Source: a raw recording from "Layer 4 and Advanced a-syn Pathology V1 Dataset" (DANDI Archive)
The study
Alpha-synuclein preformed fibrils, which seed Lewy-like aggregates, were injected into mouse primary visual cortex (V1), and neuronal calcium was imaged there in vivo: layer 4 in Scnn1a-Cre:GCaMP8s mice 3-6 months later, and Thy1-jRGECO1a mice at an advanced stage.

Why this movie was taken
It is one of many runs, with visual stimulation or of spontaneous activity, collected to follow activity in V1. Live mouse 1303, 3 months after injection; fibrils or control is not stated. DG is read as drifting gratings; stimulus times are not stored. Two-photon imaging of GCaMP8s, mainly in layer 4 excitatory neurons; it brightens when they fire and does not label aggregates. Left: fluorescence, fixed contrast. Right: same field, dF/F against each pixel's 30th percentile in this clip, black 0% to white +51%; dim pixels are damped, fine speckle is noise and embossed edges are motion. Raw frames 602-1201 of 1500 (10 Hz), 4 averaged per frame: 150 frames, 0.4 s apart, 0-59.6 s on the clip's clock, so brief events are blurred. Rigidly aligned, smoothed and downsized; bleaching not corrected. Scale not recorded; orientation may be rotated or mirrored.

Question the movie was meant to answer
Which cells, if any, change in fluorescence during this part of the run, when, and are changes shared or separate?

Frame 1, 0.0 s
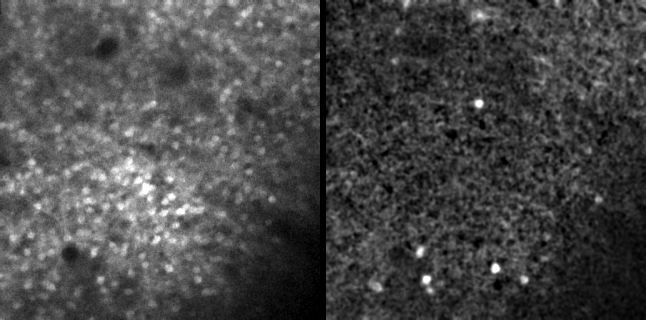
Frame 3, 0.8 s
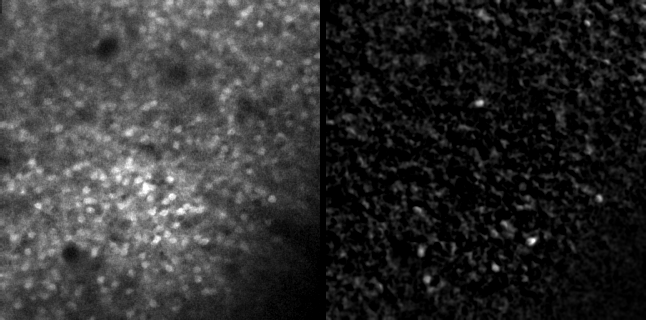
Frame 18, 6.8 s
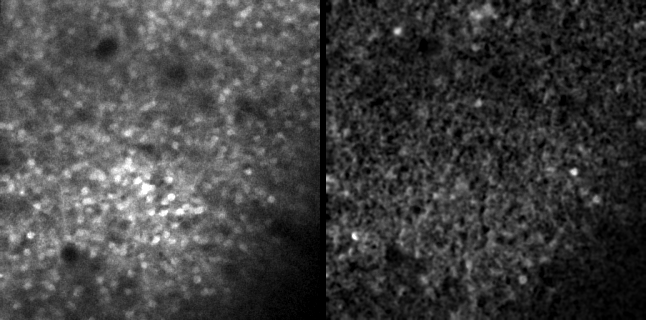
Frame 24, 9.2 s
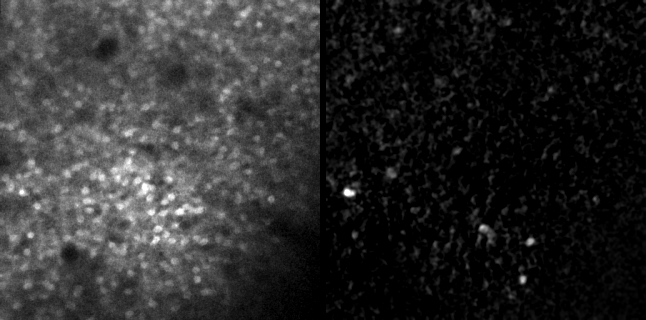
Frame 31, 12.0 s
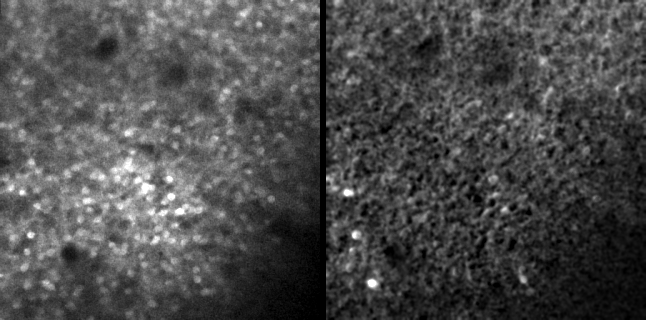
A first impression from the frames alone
A 4.0 s rhythm in a run with no stored stimulus times. Seen: haze and active-cell number tend to rise every 4.0 s, in the same phase in each third of the clip (summary analysis). The same period appears in somata in two other grating runs but not in a fourth grating run or two spontaneous runs. Inference: a repeating grating cycle is the simplest cause, and the missing stimulus timing might be recoverable from the activity. Arousal, haemodynamic absorption, axial movement or stimulus-screen light could also contribute to the haze. Compact cells rising against falling haze show that the haze alone does not explain everything.

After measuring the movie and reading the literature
Hidden 4-second rhythm in visual cortex
Although the stimulus times were not saved with this recording, the background glow and about 90 of 315 brain cells brighten on a 4-second cycle, most likely because moving stripes were being shown at that pace, but this was not checked against a stimulus log.

What could not be tested comes first: there is no stimulus log and no record of running, pupil, depth or blood absorption. The rhythm below is seen; that gratings cause it is inferred.

Layer 4 is the main visual input layer, so repeated gratings should brighten both its cells and the neuropil around them. In the main clip haze and surround-subtracted somata have best periods of 3.99 and 4.00 s, with phase slipping 0.05-0.12 s between halves. Ninety-one of 315 cells are individually locked, about three expected; on repeat 89 lock at 4.0 s and no more than two at any of six other periods. Eleven of the 91 peak over a second from the haze, some while it falls.

The rhythm is found in 57 of 306 cells in this mouse's other grating run and 55 of 310 in mouse 1845, but only 10-13 of 264 in mouse 1004. The two spontaneous runs give 4-7 of 325 and 1 of 284. Mouse 1845's mean signal is weak and its phase slips by about half a second, so the claim there rests on single cells. With injection status unknown, no difference between mice can be ascribed to pathology.

Screen light is a poor main cause: two of two vessel lumens swing three to five times less than the tissue around them, although a small leak remains possible. Gain change does not explain the differently timed cells. In-plane motion is small, with a mild vertical excess at 0.25 Hz; axial motion is unmeasured. Averaging puts ten frames in a cycle, but equally processed spontaneous clips stay near chance and no frames are duplicated.

I looked for a fixed stimulus order. With each cell's mean cycle removed, the active set in the main run recurs at eight cycles, 32 s (0 of 5000 shuffles; best in 46 of 50 half-samples of cells; 17 of 315 cells individually). Eight directions in fixed order would do this. But the result vanishes without high-pass filtering, rests on seven cycle pairs, and does not replicate robustly in three other grating runs. A synthetic control shows the test is insensitive. I give it about even odds, for this run only. Peak times on the run clocks do not cluster significantly, so stimulus onset is not recovered.

The biology is ordinary. Reliable grating-driven neuropil in mouse V1 is published (PMC5519560), as are grating responses in Scnn1a layer 4 cells (PMC6971207). The record contains no timing and no source paper was found. What remains new is technical: the grating period of an unlogged public dataset, with the full 150-s runs the obvious next test.

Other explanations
1. Additive screen light as main cause, about 2%. In the main clip swing scales with brightness; lumens swing 3.1 and 3.2 units against 9.7 and 15.4 in their rings (2 of 2 lumens), so the reader's refuter is not met. A small leak is not excluded: fit intercept 1.2 units, dark corner 1.0 with 44% of its pixel values clipped. Against generality: scaling holds in main, rec_16239146 and 1845, not in 1004 (slope negative).

2. Laser or detector gain, about 2%. Lumens and rings share a 4-5% relative swing, as gain or out-of-focus haze would give. Gain cannot make 11 of 91 locked cells peak over 1 s away from the haze.

3. Motion, about 3%. Main dx and image correlation show no excess at 0.25 Hz (0.5x, 0.6x neighbours), but dy is 2.7x, with total SD only 0.18 px. Spontaneous rec_16239157 has a dx peak of 6.7x without clear cell locking. Axial motion is not measured.

4. Arousal, internal oscillation, breathing or heartbeat alias, about 3%. Unmeasured; a fixed 4.00 s over 15 cycles makes it unlikely (inference).

5. Haemodynamic absorption, unmeasured; may add to haze, about 5% as its main cause. It does not readily explain cells rising while haze falls.

6. Projection, averaging or excerpting. Single plane, no projection. Averaging four frames makes exactly 10 bins per cycle, but identical processing leaves spontaneous clips near chance and no frame pair is duplicated. The excerpt limits precision. High-pass filtering does affect the 32-s result, so that part could be partly produced by analysis.

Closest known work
Nearest: PMC5519560 (opened passages): layer 2/3 mouse V1, OGB or GCaMP6s; neuropil responds to moving gratings more reliably than nearby somata. Same: grating-driven haze with sparser soma responses. Differs: layer, indicator, 0.5-0.6 s stimuli, known timing, no fibrils. It reports a typical lumen/neuropil ratio of 0.6, so some neuropil signal in lumens is expected.

PMC6971207 (opened passages): Scnn1a-Cre layer 4, GCaMP6f, soma and neuropil responses; tuning with eight directions, 3 s on and 5 s grey, pseudo-random. Same driver and layer; differs in one-photon endoscopy, timing and order.

PMC7092962 (opened passages): about 90% of layer 4 cells responsive, known stimulus times.

PMC8643497 (opened passages) and PMC11785254 (one passage): fibril-seeded mice with cortical hyperactivity; no grating rhythm in the passages read.

One search on timing inferred from activity gave abstracts only, none opened. Left as new: only the 4-s period of this dataset's unlogged grating runs, a technical detail.

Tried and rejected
- Screen light as sole source, in-plane motion (with the dy caveat), duplicated frames.
- Negative periods for the cell test: six other fold periods, 0-2 cells each in main, at most 6 in any run.
- Common start on the run clock: not significant (p 0.17 and 0.08).
- Stimulus on/off boundaries from population similarity: none clear.
- 32-s test with the common cycle left in: family p 0.002 in main, 0.27 in mouse 1845, 0.96 in rec_16239146.
- 32-s test without high-pass: fails in all six movies. I therefore withdrew 'about 70%' and the claim that several runs share the order.
- Positive control by injection: weak sensitivity.
- Lags of 3 and 5 cycles: z 2.0 and 3.0 in main, but some controls also rise at lag 5; not claimed.
- Mouse 1004's 6.3-s haze peak not pursued.

